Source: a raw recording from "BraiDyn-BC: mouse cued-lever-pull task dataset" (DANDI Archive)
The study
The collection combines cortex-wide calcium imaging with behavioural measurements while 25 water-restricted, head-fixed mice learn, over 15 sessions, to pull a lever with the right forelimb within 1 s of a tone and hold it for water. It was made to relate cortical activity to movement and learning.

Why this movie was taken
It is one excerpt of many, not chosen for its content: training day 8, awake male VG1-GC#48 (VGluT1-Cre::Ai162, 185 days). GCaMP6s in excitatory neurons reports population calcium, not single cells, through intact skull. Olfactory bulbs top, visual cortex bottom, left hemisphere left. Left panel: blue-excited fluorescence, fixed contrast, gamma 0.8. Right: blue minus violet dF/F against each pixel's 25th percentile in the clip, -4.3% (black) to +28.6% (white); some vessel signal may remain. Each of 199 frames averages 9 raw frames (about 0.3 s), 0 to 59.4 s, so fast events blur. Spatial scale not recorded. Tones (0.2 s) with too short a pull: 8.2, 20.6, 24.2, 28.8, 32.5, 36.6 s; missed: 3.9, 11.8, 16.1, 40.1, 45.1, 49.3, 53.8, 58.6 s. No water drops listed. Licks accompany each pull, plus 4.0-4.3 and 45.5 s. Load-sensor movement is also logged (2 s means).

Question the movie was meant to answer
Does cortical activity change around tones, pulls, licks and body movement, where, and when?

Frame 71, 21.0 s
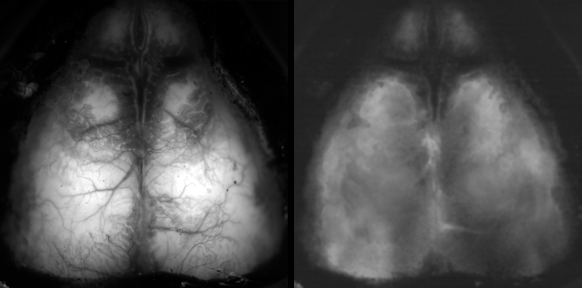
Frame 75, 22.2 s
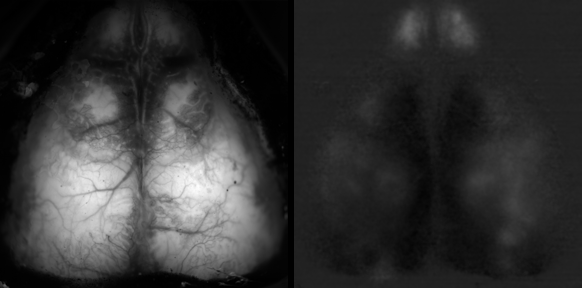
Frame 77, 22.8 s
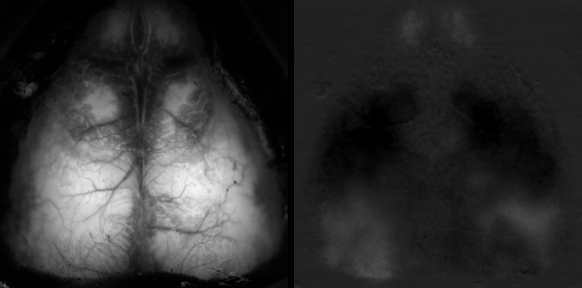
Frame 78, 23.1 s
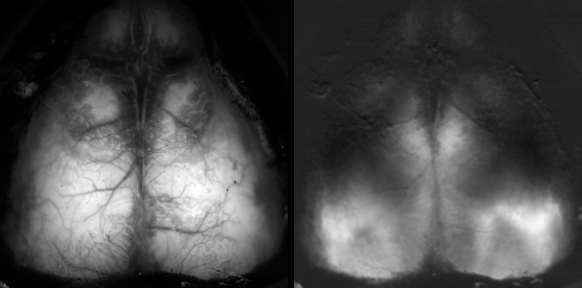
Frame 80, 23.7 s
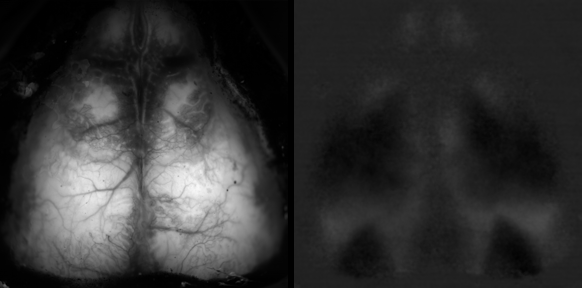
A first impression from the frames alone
Brief posterior-midline burst without a pull, lick or tone, whose V1 core turns sharply silent. Seen: at 22.8 s frontal and lateral cortex are deeply low. By 23.1 s a bright posterior arch and a midline strip switch on together. At 23.7 s mirror-symmetric wedges, probably V1, lie below baseline with weakly active rims. The next tone is at 24.2 s, and load is about 0.1 of its mean. Known: visual, retrosplenial and medial frontal cortex are strongly interconnected. Inference: an internal event, such as one coupled to hippocampal output, a microarousal, a twitch or an abnormal synchronized discharge, drives higher visual and midline areas more than V1. Motion is slight and cannot easily create this area-shaped pattern.

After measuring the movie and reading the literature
Brief joint flashes in visual and midline cortex
In two mice, visual and midline areas of the cortex flashed on together for about half a second eight times in three one-minute clips, six of them with no lever pull, lick or tone logged at that moment, and the trigger is not visible in this recording.

What triggers these bursts is untested: no eye, face, pupil or hippocampal signal was available here. What can be seen is the following.

At 23.1 s, with no pull, lick or tone logged, visual and midline cortex of both hemispheres light up together and fade within about half a second. Higher-visual regions reach 19-23%, probable V1 15-17%, medial frontal cortex 12% and retrosplenial cortex 10%; somatosensory cortex barely changes. Area names are inferred from position.

For this burst the signal looks like calcium: it is in the blue panel alone, and the implied violet signal moves by only about 1%. Shifting the image by 0.3 pixel would change these regions by less than 1%.

'Sharply silent' is too strong for V1. It is strongly recruited, then drops to a level it often visits (11th to 16th percentile). Its surround stays active longer, which draws the dark wedges.

I counted 8 such bursts in 3 of 6 clips, from 2 of 3 mice. Six of 8 have no logged pull, lick or tone; one follows a missed tone and one falls inside a pull. Load is low in five of those six. Weaker versions occur in another clip of the first mouse. The third mouse, awake, shows fast events of a different shape, and no fast burst occurs in the anaesthetised clip, though slow rises there share the pattern. So speed and size, not pattern alone, set the bursts apart.

All 8 bursts come with a small upward image shift, which suggested a twitch. But motionless anatomy given only the observed brightness change yields the same shift: predicted -0.178, observed -0.175 pixel at frame 78. The authors aligned frames using blue images. The shift is therefore probably a by-product of registration and neither proves nor excludes movement.

A small unlogged behaviour is my leading inference, at about 40%. Saccades drive mouse V1 without retinal input, about three per minute. An internal event is possible, although awake ripples were reported with retrosplenial deactivation in voltage. Anticipation is a rival I noticed late: all six unlogged bursts precede a pull by 0.6-2.1 s, untested against chance. Epileptiform discharge is less likely, since known events are largest anterolaterally and the authors report none.

Nine-frame averaging hides the order of areas within 0.3 s, and one-minute excerpts give no reliable rate. The nearest opened paper is the saccade study; only the joint posterior-midline pattern remains new. The decisive test is to align unaveraged frames to the 100 Hz eye and face videos.

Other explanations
1) Hippocampal-ripple-coupled or other internal event, about 25%. For: retrosplenial involvement, low load. Against: awake ripples were reported with dominant voltage deactivation, strongest in agranular retrosplenial cortex. No LFP here.

2) Anticipation or preparation, about 15%. By my reading of the event list, all six unlogged bursts are followed by a pull within 0.6-2.1 s. I noticed this after the fact and did not test it against chance; pulls are frequent, tones come at random intervals of 3-4 s, and frames 75 and 198 do not fit.

3) Abnormal synchronized discharge, about 10%. For: brief, large, bilateral. Against: published events are largest anterolaterally and only sometimes visual or retrosplenial; the authors report none; hemisphere balance and V1 involvement vary here.

4) Light reaching the eyes, about 5%. Task in darkness with a light shield; light not logged.

5) Motion, blood flow or processing artefact, about 5%. For: matched bursts coincide with an upward image shift (ranks 1, 2 of 199 in the main clip; 1-8 on day 14; 1 in the second mouse). Against: motionless anatomy with only the observed brightness change reproduces it (predicted -0.178, observed -0.175 px at frame 78; correlation outside bursts 0.86 in this clip, 0.71-0.86 across six). The authors aligned both channels with vectors from blue frames. The shift is best read as activity-biased registration. My simulation used plain cross-correlation, not their code, and a smaller real movement is not excluded.

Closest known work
Nearest opened: PMC9534749 (passages), saccade responses in mouse V1 that persist without retinal input, via pulvinar. Same: visual cortex active without visual input, similar rate. Differs: neurons in V1 and thalamus, eye tracked. Left as new: only the joint higher-visual, retrosplenial and medial frontal pattern, with its cause unknown.
PMC13326863 (opened, passages): brief spontaneous whisks with body twitches and pupil change modulate auditory cortex. Differs: area and scale.
PMC5604087 (opened, passages): brief large bilateral events in some GCaMP6 lines. Differs: mainly anterolateral.
PMC9876570 (opened, passages): cortex around awake ripples. Differs: voltage deactivation dominant.
PMC7096182, PMC7181800 (not opened, abstracts): retrosplenial coupling to ripples.
PMC10506534 (not opened, abstract): saccade-responsive neurons across visual areas.

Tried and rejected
Real twitch from image shift: rejected after the static-anatomy simulation (a first version failed on a library argument). The whole-image registration in a check found no shift, but it is brightness-weighted and blind to this bias. Correlation of shift with posterior activity outside bursts is open to the same bias. Active V1 silencing: rejected, V1 stays in its usual low range.

Against specificity: the spatial pattern alone is not unique. Slower rises in the main clip (0.77 and 0.76, frames 32 and 49) and in the anaesthetised clip (up to 0.83) also match it; what separates the bursts is size and speed. Frame 132 on day 14 passes the fast threshold but matches poorly (0.58) and was not counted. Fast events in the third mouse do not match.

Averaging and excerpting: nine raw frames per image blur timing, so order within 0.3 s is unknown and 0.5 s is a rough width. 'Below baseline' depends on each pixel's 25th percentile in the clip. One-minute excerpts cannot give a reliable rate. None of these should create the area pattern in frame 78, since it is also in the blue panel. Literature absence is weakly tested: a check gave nothing useful, a check was refused.

